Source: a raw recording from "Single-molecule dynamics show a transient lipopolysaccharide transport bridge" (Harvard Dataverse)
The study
The authors film single dye-labelled subunits (LptA, B, C, D or E) of the machine that carries LPS from the inner to the outer membrane in bacteria (inferred to be live Escherichia coli), using TIRF microscopy, which lights only the side of each cell next to the coverslip.

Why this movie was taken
It is one of several control recordings for spot-lifetime measurements. Grey shows labelled LptB, the cytoplasmic ATPase of the inner-membrane complex (subunit inferred from strain numbers; tag and dye unknown). Cells carry an arabinose-inducible LptC-LptA fusion, here without arabinose; matching movies are induced. No stimulus during filming. Single panel, 150 frames 0.50 s apart, 0 to 74.8 s, the start of a 200 s recording. A spot-rich 30.7 µm square was cropped and enlarged to 0.080 µm per pixel, lightly smoothed and background-subtracted, with fixed contrast and no bleach or drift correction. Cell outlines are not shown; spots can vanish by bleaching, blinking or leaving the lit zone, and some may be dye on the glass. Brightness and spot counts cannot be compared between movies.

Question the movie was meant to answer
How long do individual LptB spots stay visible, and how do they behave, when the fusion is not induced?

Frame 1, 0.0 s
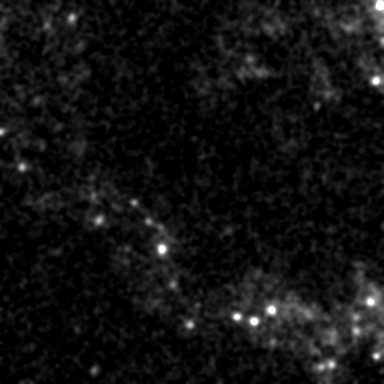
Lipopolysaccharide is made in the inner membrane and must cross the periplasm to reach the outer membrane of these bacteria, inferred to be *E. coli*. From other work, two LptB ATPases sit on the cytoplasmic side of LptF and LptG and burn ATP to extract LPS. The LPS then passes to LptC, along a periplasmic bridge of LptA, and into LptD-LptE in the outer membrane. An intact bridge should tether the inner-membrane motor to the far less mobile outer-membrane translocon, so how long an LptB spot stays in place may report how long that connection lasts. Without arabinose, the LptC-LptA fusion should be largely absent, giving a baseline for the induced movies.

At the start, some labelled LptB already appears as compact, diffraction-limited spots, including three bright neighbours and a looser chain, while faint haze surrounds several of them. Freely diffusing LptB would smear out, so the sharp spots are probably LptB held in slow or anchored complexes, although dye stuck to the glass would look the same. The haze may be mobile or deeper LptB, or cell autofluorescence. Unequal brightness could reflect one or two dyes per LptB dimer, or depth in the lit zone. One frame cannot yet give mobility or lifetime.

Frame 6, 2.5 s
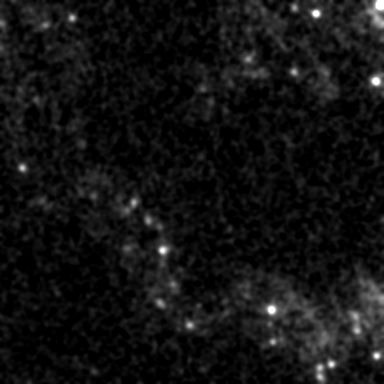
LptB now splits into molecules that hold still and molecules whose signal ends or begins within a second or so. Several keep their place throughout, including the bright member of the chain and one of the three bright neighbours, as expected for LptB in anchored complexes, though dye on the glass would do the same. The other two neighbours stay put, dim for one frame and are gone by 2.0 and 2.5 s. Losing signal without moving away fits bleaching, with the dim frame a dye that failed mid-exposure or one of two dyes in a dimer failing first; rapid release into fast diffusion is also possible.

Near the upper cells, one LptB spot becomes bright by 1.5 s and another appears by 2.0 s, both remaining at 2.5 s. These could be molecules that have just been captured, entered the lit zone or stopped blinking. Such brief lifetimes alone cannot show bridge disassembly.

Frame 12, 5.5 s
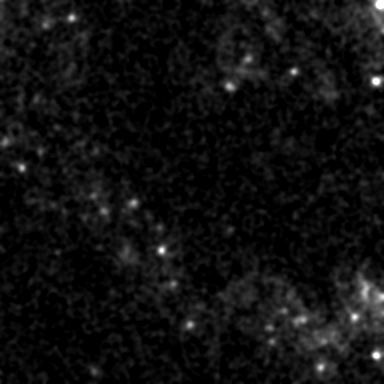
LptB keeps dividing into long-lived and short-lived stationary signals, so any dwell time here will be a broad distribution. Several molecules stay in place throughout, including the bright one in the chain and two near the cells at the edge of the field, as expected for slow or anchored complexes, or for dye on the glass. In the lower cells, a very bright LptB stays steady through 4.5 s, is dim at 5.0 s and is gone by 5.5 s without moving. A bright molecule beside the upper cells ends more abruptly, between 4.5 and 5.0 s. Both fit bleaching, though fast release remains possible.

Elsewhere in the upper cells, an LptB signal appears at 3.5 s, is missing at 4.0 s and returns to the same place from 4.5 to 5.5 s. Blinking, or a brief excursion from the lit zone, probably explains this better than unbinding and rebinding, and it would split one stay into two. At the edge of the lower cells, another LptB does much the same: it is bright at 3.5 s, dims by about half at 4.0 s, is bright again at 4.5 s within 0.2 µm, and is gone by 5.0 s. A dye flickering at one site fits this better than mobile LptB pausing in passing.

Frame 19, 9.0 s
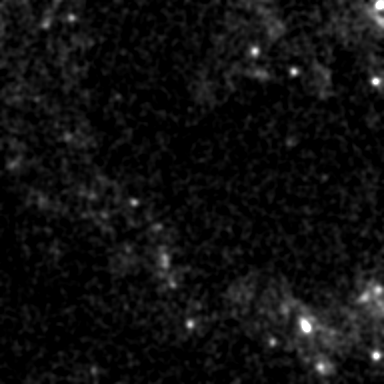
LptB now shows mobility as well as loss of signal, so some molecules look slowly mobile or intermittently held rather than permanently fixed. The chain's bright LptB, steady through 7.0 s, breaks into a dim smear at 7.5 s, lies about 0.5 µm away at 8.0 s beside a second signal, and is only a smear again by 8.5 s. This weakens the earlier anchored-complex or dye-on-glass reading for that signal: it may have been released within the membrane, although loss of one molecule and arrival of another would look alike. Other LptB spots keep their positions throughout, so stage drift cannot explain it.

In the lower cells, an LptB signal shifts about 0.6 µm between 7.0 and 8.0 s, then becomes very bright and elongated at 9.0 s, probably as two molecules overlap. Nearby, an LptB is bright at 6.0 s, within about 0.5 µm of the site that flickered at 3.5 to 4.5 s, so a revisit or a blinking dye is as likely as a brief pause.

In the upper cells, one molecule dims at 6.0 s and is missing at 6.5 s, but an LptB lights up about 0.55 µm from that place at 7.5 s and fades by 8.5 s, so the loss may not have been final bleaching. A different LptB lights up there at 9.0 s. None of this identifies LptB's partners.

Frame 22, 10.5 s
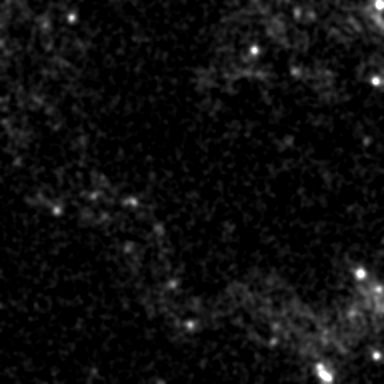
LptB in the lower cells keeps turning over while other molecules hold their positions. The very bright, elongated signal becomes one dimmer, round spot at 9.5 s, about 0.25 µm away, and is gone by 10.0 s. Loss in two steps supports the earlier reading of two overlapping molecules, and the brief meeting need not mean they bound each other. Bleaching, or fast movement that blurs the signal, could explain each loss.

Nearby, a faint LptB signal at 10.0 s becomes sharp and bright at 10.5 s, about 0.3 µm away. This is what capture of a mobile molecule would look like, although a different dye lighting up is equally possible. Toward the lower edge, a second LptB joins a persistent one and dominates by 10.5 s.

In the upper cells, one molecule drops in brightness at 9.5 s but stays in place, fitting loss of one of two dyes or a change in depth. The chain's dim smear lasts until 10.0 s, then fades, consistent with mobile LptB.

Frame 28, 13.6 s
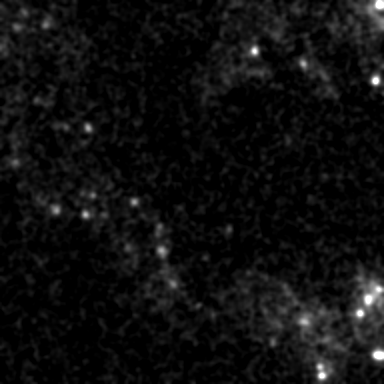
LptB turns over quickly in the lower cells while other molecules hold position, with short-lived signals at several separate places. The molecule that sharpened at 10.5 s stays put through 11.5 s and is gone by 12.0 s. Its short stay could be brief capture, but bleaching would look the same. Nearby, an LptB sharp at 11.0 and 11.5 s dims, reappears about 1 µm away at 12.6 s, and is sharp again at 13.6 s. Release, diffusion and renewed holding would give this sequence, as would two separate molecules. Another LptB lights up beside it at 13.1 s.

In the upper cells, one bright LptB dims from 11.5 to 12.6 s and recovers at essentially the same place by 13.1 s. That reversibility argues against bleaching and for blinking or a change in depth, so dimming alone cannot be scored as dye loss or unbinding. Two other stationary molecules vanish without moving, as bleaching predicts, while two near the edge of the field persist throughout. Beside one of these, a second LptB lights up at 11.0 s about 0.4 µm away and stays, so what looks like one edge spot is now two molecules with separate clocks.

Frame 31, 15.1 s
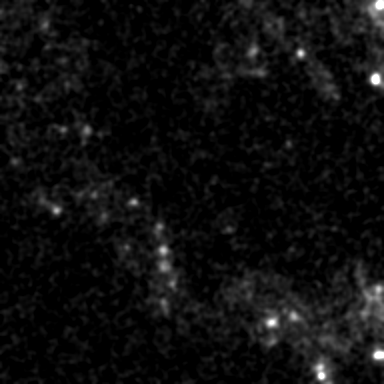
In the lower cells, LptB shows both behaviours that shorten a measured stay: sudden loss of signal, and slow movement. Two bright neighbours end one after the other, by 14.1 and 14.6 s, without visibly moving, which fits independent bleaching or fast release. Nearby, a diffuse LptB signal becomes elongated at 14.1 s, then rounder, shifting by roughly 0.9 µm over 1.5 s. That stepwise shift suggests slow motion in the membrane rather than fixed attachment, though overlapping molecules could contribute. Another LptB appears beside it at 14.6 s and is brighter at the same place at 15.1 s, as expected for capture or a dye turning on.

The chain's LptB fades at 14.1 s and returns to nearly the same place by 15.1 s, so blinking or revisiting could split one stay there. In the upper cells, the LptB that recovered at 13.1 s dims again at 15.1 s. LptB near the edge stays put throughout, ruling out drift.

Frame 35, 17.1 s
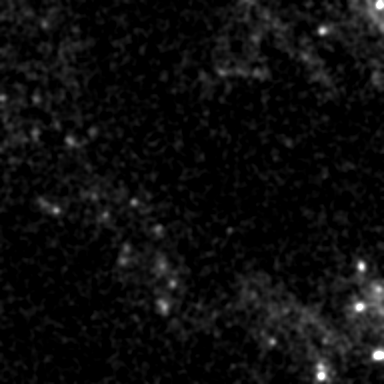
A long-lived LptB near the edge of the field ends its stay: it holds a steady level through 16.1 s, weakens without moving at 16.6 s and is almost gone by 17.1 s. A constant level followed by one partial frame is what a single dye going dark would give, after at least 16 s in view, so bleaching may limit the longest measurable stays, although fast release would look alike. The other persistent molecules at the edges remain.

In the lower cells, one of two neighbouring LptB signals vanishes in place by 16.1 s. The other shifts about 0.6 µm between 16.1 and 16.6 s, then is lost, as slow membrane motion before release or bleaching would produce. A fainter one just below holds still throughout. Further over, an LptB bright at 15.6 and 16.1 s nearly disappears, and one lights up about 0.8 µm away at 17.1 s, either the same molecule moving or a replacement.

The chain's LptB flares only at 16.1 s, probably as two molecules briefly overlap. In the upper cells, an LptB appears at 16.1 s and remains, wandering slightly.

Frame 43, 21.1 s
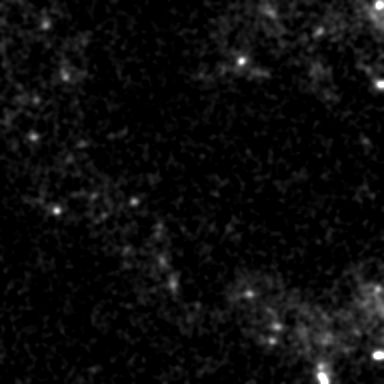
LptB in the lower cells is again held briefly and then lost. One bright molecule, seen at 17.1 and 17.6 s, is gone by 18.1 s, and a signal at nearly the same site at 20.1 and 20.6 s could be a blink ending or a new arrival. Another holds still through 19.6 s, while haze beside it sharpens into a second bright LptB about 0.9 µm away, as capture of a mobile molecule would look. The newcomer is gone at 20.1 s, when its neighbour is still visible but dimmer, and the neighbour follows by 20.6 s. Losses one frame apart, with other LptB still visible nearby, argue against a focus change and fit separate bleaching or fast release.

Further over, an LptB that appears by 18.6 s keeps its place through 21.1 s but varies in brightness, which cannot be read as binding and unbinding. In the upper cells, a faint signal near one site until 19.6 s is replaced by a sharper one about 1.8 µm away at 20.6 s, which is brighter at 21.1 s. This could be diffusion then capture, or two molecules. Two LptB spots in the chain persist throughout.

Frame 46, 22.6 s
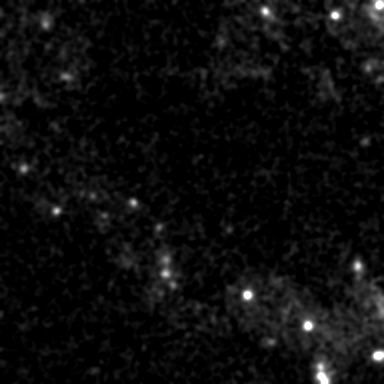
In the lower cells, LptB gains several sharply held molecules at once, as capture into slow complexes would look, although dyes switching on would give much the same picture. A dim LptB brightens in place by 21.6 s and stays bright. A change in depth, a recovering dye or a second LptB at the site could each explain that. Its dim neighbour disappears as a very bright LptB appears about 2.3 µm away. This one is slightly elongated at 21.6 s and then compact and still, suggesting either motion that soon stopped or a brief overlap. The gap is too large to call them one molecule. Toward the edge, a sharp LptB is back at 22.6 s, within about 0.3 µm of the site that was lit at 17.1 to 17.6 and 20.1 to 20.6 s. Three lightings of one place could be a blinking dye or repeated capture at one site, so this is not clean evidence of a new capture.

In the upper cells, the LptB that was bright at 21.1 s dims without moving and is gone by 22.1 s, fitting bleaching or release. Another is bright at 21.6 s, diffuse at 22.1 s and sharp again at 22.6 s, so that dip was not a final loss. A third switches on by 22.1 s and holds. The two persistent LptB spots in the chain remain.

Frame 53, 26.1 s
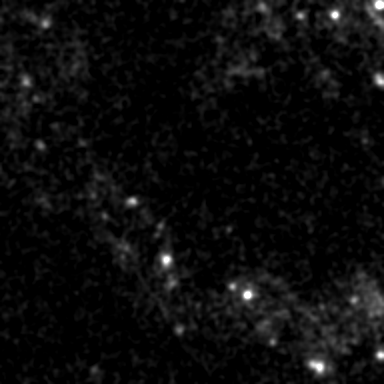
LptB in the lower cells shows a loss that looks stepwise but is not cleanly at one place. The very bright molecule that stopped at 21.6 s drops to about half by 23.1 s, holds that level at 23.6 s and is gone by 24.1 s, yet the weaker signal lies about 0.3 to 0.4 µm from the bright one. A bright LptB lost beside a dimmer neighbour, or a short move, fits that offset better than two dyes on one dimer bleaching in turn. The LptB toward the edge that lit at 22.6 s fades by 23.1 s, lingers weakly to 24.1 s and is gone by 25.1 s, so any hold was brief.

The bright neighbour stays fixed throughout. About 1.3 µm from it, a diffuse LptB signal at 25.1 s sharpens by 25.6 s and remains, resembling capture or slowing of a mobile molecule, or a dye switching on.

In the chain, two LptB end in place by 23.6 and 24.1 s. Farther along, two close signals merge into one bright spot at 23.6 s, then spread, and one dominates by 25.1 s, suggesting slow motion or alternating dyes. At the edge, the older of two overlapping LptB is lost by 23.6 s while the newer holds, and at 26.1 s an LptB lights up about 0.35 µm from where another edge molecule ended at 17.1 s.

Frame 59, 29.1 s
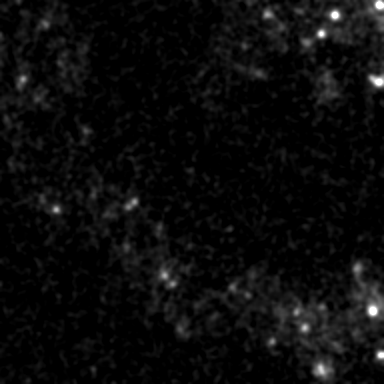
A long LptB stay in the lower cells ends, and its course fits dye loss better than movement. The bright, fixed neighbour, apparently the molecule that brightened at 21.6 s, stays steady through 28.1 s, weakens at 28.6 s and is only a trace at 29.1 s, all at one position. Bleaching mid-exposure or of two dyes in turn, or fast release, could explain that.

Beside the edge haze, one LptB sharpens at 28.1 s and is gone by 29.1 s, while another about 2 µm away appears at 28.6 s and brightens sharply in place. Both are present at 28.6 s, so these are separate molecules, and the second resembles capture or dyes switching on.

The chain's bright LptB dims, recovers at 27.1 s, then stays weak. At 29.1 s the signal lies about 1.2 µm away, through movement or replacement. In the upper cells, LptB appears at 27.6 s, is missing at 28.1 s and returns to nearly the same place at 29.1 s, through blinking or revisiting. Three edge molecules persist.

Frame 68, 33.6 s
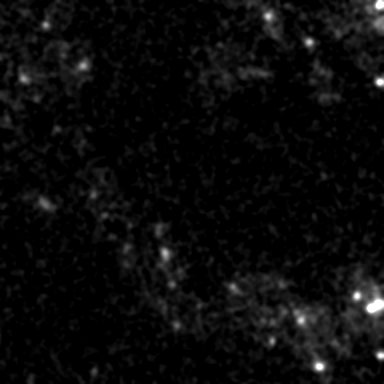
The bright LptB beside the edge haze in the lower cells is holding for a longer stay, while a neighbouring site goes on and off. The bright molecule, visible since 28.6 s, keeps its place. Its signal stretches at 33.1 s and shows a second lobe about 0.6 µm away at 33.6 s, as a second LptB arriving or a dye switching on would produce. Close by, a faint LptB signal at 30.6 s is followed about 1 µm away by a brighter one at 31.6 and 32.1 s, which weakens by 33.1 s and is bright at 33.6 s. That second place is the one already lit at 28.1 and 28.6 s, so a blinking dye or return to one site explains it at least as well as slow motion followed by capture.

In the upper cells, two bright LptB end in place, by 30.1 and 30.6 s, while a weaker neighbour persists, as independent bleaching or release predicts. The second had held a constant level since 22.1 s and went dark within one frame, the pattern of a single dye.

In the chain, one LptB site is dark at 30.1 and 30.6 s, bright at 31.1 s, then shifts about 0.6 µm, suggesting blinking or a revisit followed by slow motion. The edge molecules persist, so drift remains unlikely.

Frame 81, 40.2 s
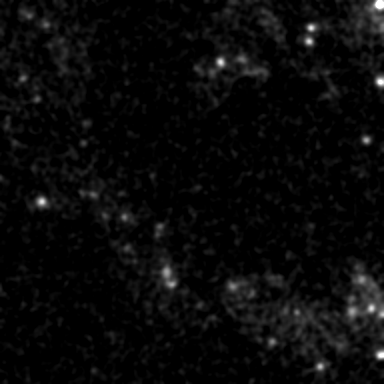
LptB in the lower cells loses and partly regains signal without leaving its site, so a fall in brightness does not mark the end of a stay. The second lobe beside the bright molecule is gone by 34.6 s. The bright signal then falls to about half by 35.6 s, but an LptB keeps that position through 40.2 s, flickering and recovering nearly to its earlier level at 37.6 s. That recovery fits blinking or a change in depth better than permanent loss of dyes in turn, although two molecules sharing the site remain possible. The neighbour that sharpened at 33.6 s stays bright through 35.1 s, drops abruptly by 35.6 s and is dark by 36.1 s. Signal returns within about 0.4 µm of it from 38.7 to 39.7 s, so that site again behaves like a blinking dye or a place LptB revisits.

In the upper cells, a second LptB appears at 35.1 s about 1.2 µm from a persistent one, and both hold still through 40.2 s, as anchored complexes or dye on the glass would.

The chain's LptB shifts more than 1 µm by 34.6 s, is missing at 37.1 s and is clear again near that new position by 39.2 s, through blinking or a revisit.

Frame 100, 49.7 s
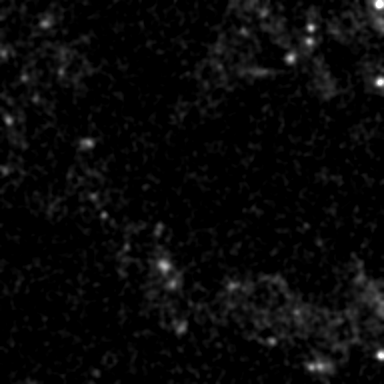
LptB now shows one stay that ends with possible movement and a site that seems to be revisited. In the lower cells, the flickering LptB beside the edge haze keeps its place through 46.2 s, about 17 s after it was first seen there. At 46.7 s that site has faded and a brighter signal lies about 1 µm away; it stays at 47.7 s, and by 48.2 s only haze remains. Release and brief recapture could do this, but the extra brightness makes a different molecule, or two overlapping, at least as likely. Deeper in these cells, a faint LptB holds one site throughout, and brighter signal lies within about 0.7 µm of it at 41.7 s and again, closer, at 45.2 s, suggesting passing neighbours.

Beside the chain, a bright LptB is steady through 45.2 s, then dim and smeared at 46.7 s and gone by 48.2 s, as slow motion before loss would look.

In the upper cells, the paired LptB still hold, about 14 s after both were first seen. A third site nearby is bright at 45.2 s, dark at 46.7 and 48.2 s, and bright again at 49.7 s, through blinking or a revisit.

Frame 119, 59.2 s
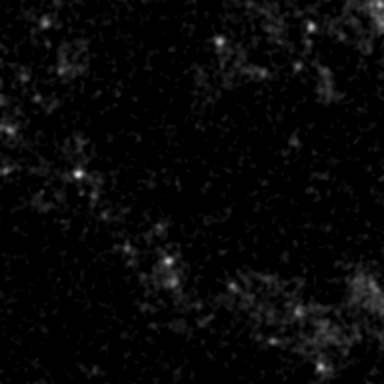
LptB loses several of its longest stays here. Two edge molecules vanish without moving, one at 53.7 s after about 27 s in place and the other by 55.7 s after about 44 s. Each held a steady level and then went dark within about a frame, so bleaching is the simplest reading, and such fixed, bright signals could also be dye on the glass. In the third, nearest the corner, a bright signal lies about 0.8 µm away at 51.2 s and is almost gone at 51.7 s, but a weaker LptB remains at the original site through 59.2 s. One of at least two molecules there may have moved off, or another lit up as one was lost. Other LptB keep their places, so drift and defocus are unlikely.

In the upper cells, one of the paired LptB dims from 56.2 s and is nearly gone by 57.7 s, roughly 22 s after the pair formed, while its partner remains, as independent loss predicts.

In the lower cells, the faint LptB keeps its site while very bright signal appears about 0.6 µm away at 51.7 s, lies about 0.4 µm away at 52.7 s and almost on the site at 53.2 s; more appears there at 57.7 s. Slow motion of a mobile LptB past a fixed one, or blinking of a second dye, could do this. A bright LptB at the edge haze, seen at 53.7 and 54.2 s, is similarly short-lived.

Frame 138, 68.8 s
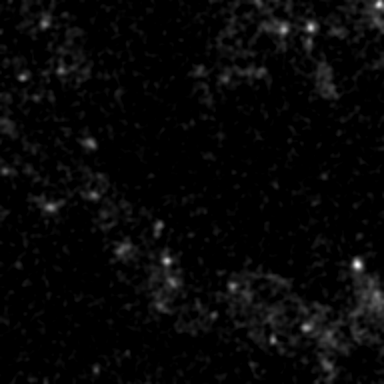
LptB in the lower cells gives a candidate for slow membrane motion, but with gaps. Beside the faint fixed LptB, a signal is very bright at 60.7 s, drops back by 61.7 s, is bright again within 0.3 µm from 62.2 to 63.3 s, and from 64.8 to 65.8 s lies about 0.6 µm from its start. It then dims and shifts on through 67.3 s, is missing at 67.8 and 68.3 s, and a signal lies about 1.4 µm from the start at 68.8 s. Two neighbours hold their sites, so this is not drift. A slowly diffusing, blinking complex fits, though the dark gaps make a chain of different molecules about as likely.

At the edge haze, one bright LptB settles by 63.8 s, holds through 67.3 s, shifts slightly at 67.8 s and is gone by 68.3 s. Another is bright about 2.7 µm away at 68.8 s. That second signal was already faintly present at 67.8 s, so a jump need not be inferred.

In the chain, an exceptionally bright signal is seen only at 60.7 s; a passing dye aggregate, or several labelled LptB together, would look like this. In the upper cells, the surviving paired LptB still holds after more than 33 s; its partner's site remains faintly lit, so the earlier near-loss may have been partial.

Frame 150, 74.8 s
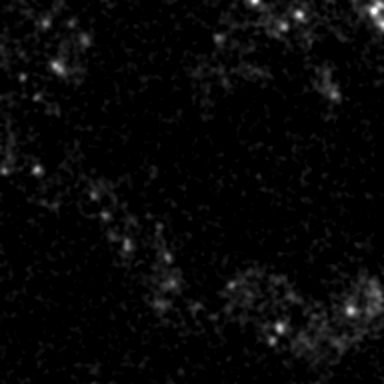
LptB's last long stay in the upper cells ends. The surviving paired molecule keeps its place and a constant level through 73.3 s and is dark at 73.8 s, about 38 s after the pair formed, as a single dye going out would look. Another LptB, 1.4 µm away, was already visible beside it at 71.8 s, so bleaching or release fits better than a jump. In the chain, an LptB that had been fixed for about 15 s ends just as plainly at 70.3 s.

In the lower cells, the signal that seemed to move slowly is missing at 69.3 s, bright from 69.8 to 70.8 s while shifting about 0.5 µm, dark at 71.3 and 71.8 s, and lit again nearby at 72.3 s. Random membrane diffusion with blinking would give this, but so would separate molecules. Two fixed neighbours remain. Beside one, a new LptB holds still at 72.8 and 73.8 s, then lies about 0.7 µm away. At the edge haze, one site is dark from 69.3 to 72.3 s and bright again at 72.8 s, through blinking or a revisit.

Without induction, LptB therefore shows visible stays from under a second to tens of seconds, but bleaching, blinking and possible glass-bound dye prevent reading these directly as bridge lifetimes.

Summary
In LPS export, known from other work, LptB hydrolyses ATP to drive extraction from the inner membrane. LptC and bridging LptA then carry LPS to LptD-LptE (PMC9972910), so a complete bridge should hold LptB nearly still. Here, without induction, LptB shows mixed behaviour for the whole movie. Many molecules appear and vanish within seconds, such as two of the three bright neighbours gone by 2.5 s. Others hold still: one upper-cell molecule lasts about 38 s (35.1 to 73.3 s), and two at the edge last about 44 s (11.0 to 55.2 s) and 27 s (26.1 to 53.2 s). Several of these long stays keep a constant brightness and end within about a frame, as single dyes going dark would. Apparent stepwise losses are less secure: one leaves a weaker signal 0.3 to 0.4 µm away (22.6 to 23.6 s), another partly recovers (35.6 to 37.6 s). A few LptB may drift slowly, as at 60.7 to 70.8 s, though dark gaps interrupt that path. Haze sharpening into spots (10.5 and 25.6 s) could be capture of mobile LptB or dyes switching on. The overall signal falls by more than half, but new spots appear to the end, so bleaching has not exhausted the visible pool.

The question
Partly answered. Without induction, LptB spots last from one or two frames to tens of seconds. About half of the brighter signals that begin and end within the movie are seen for roughly 1.5 s or less, and fewer than one in ten for more than 10 s; the clearest long stays are 27, 38 and 44 s. Many hold position until they end; some shift by 0.5 to 1.4 µm before loss or brighten again at the same site. The movie does not give a true bound lifetime. Disappearance in place looks the same for bleaching and fast release, blinking splits stays (3.5 to 4.5 s), two overlapping molecules can pass for one longer stay (the edge spot at 11.0 to 23.6 s), and glass-bound dye may supply the longest ones. Stays already under way at 0.0 s or continuing at 74.8 s are cut short. It also cannot show any effect of the fusion without the induced movie.

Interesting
1. Several faint signals, including ones in the chain and lower cells, keep the same sites and almost the same brightness from 0.0 to 74.8 s while brighter LptB turns over around them and overall signal falls by more than half. Another switches on at 25.1 to 25.6 s and persists to the end. Failure to fade makes ordinary labelled LptB less likely than an unusually stable emitter, such as autofluorescence or protected dye on the glass; confidence in the persistence is high, in the cause low. Unlabelled cells, cell outlines and varied laser exposure would separate these.

2. Some sites light up again after dark gaps. At the edge haze, LptB signal returns within about 0.5 µm of one place at least eight times (including 10.5, 17.1, 20.1, 22.6, 29.6, 53.7, 68.8 and 72.8 s). Fixed outer-membrane translocons could recapture LptB there, but blinking, or the shape of the cell against the glass, is equally plausible. Co-imaging LptD in a second colour, with dark times compared against fixed cells, would test this.

3. The slow mover in the lower cells (60.7 to 70.8 s) may be LptB in an inner-membrane complex without a bridge. Confidence is low, since the signal is missing for several frames and replacement could mimic it. Faster tracking at sparser labelling, with LptA depleted or an LptB mutant that cannot bind LptFG, should show whether this slow population grows or disappears.

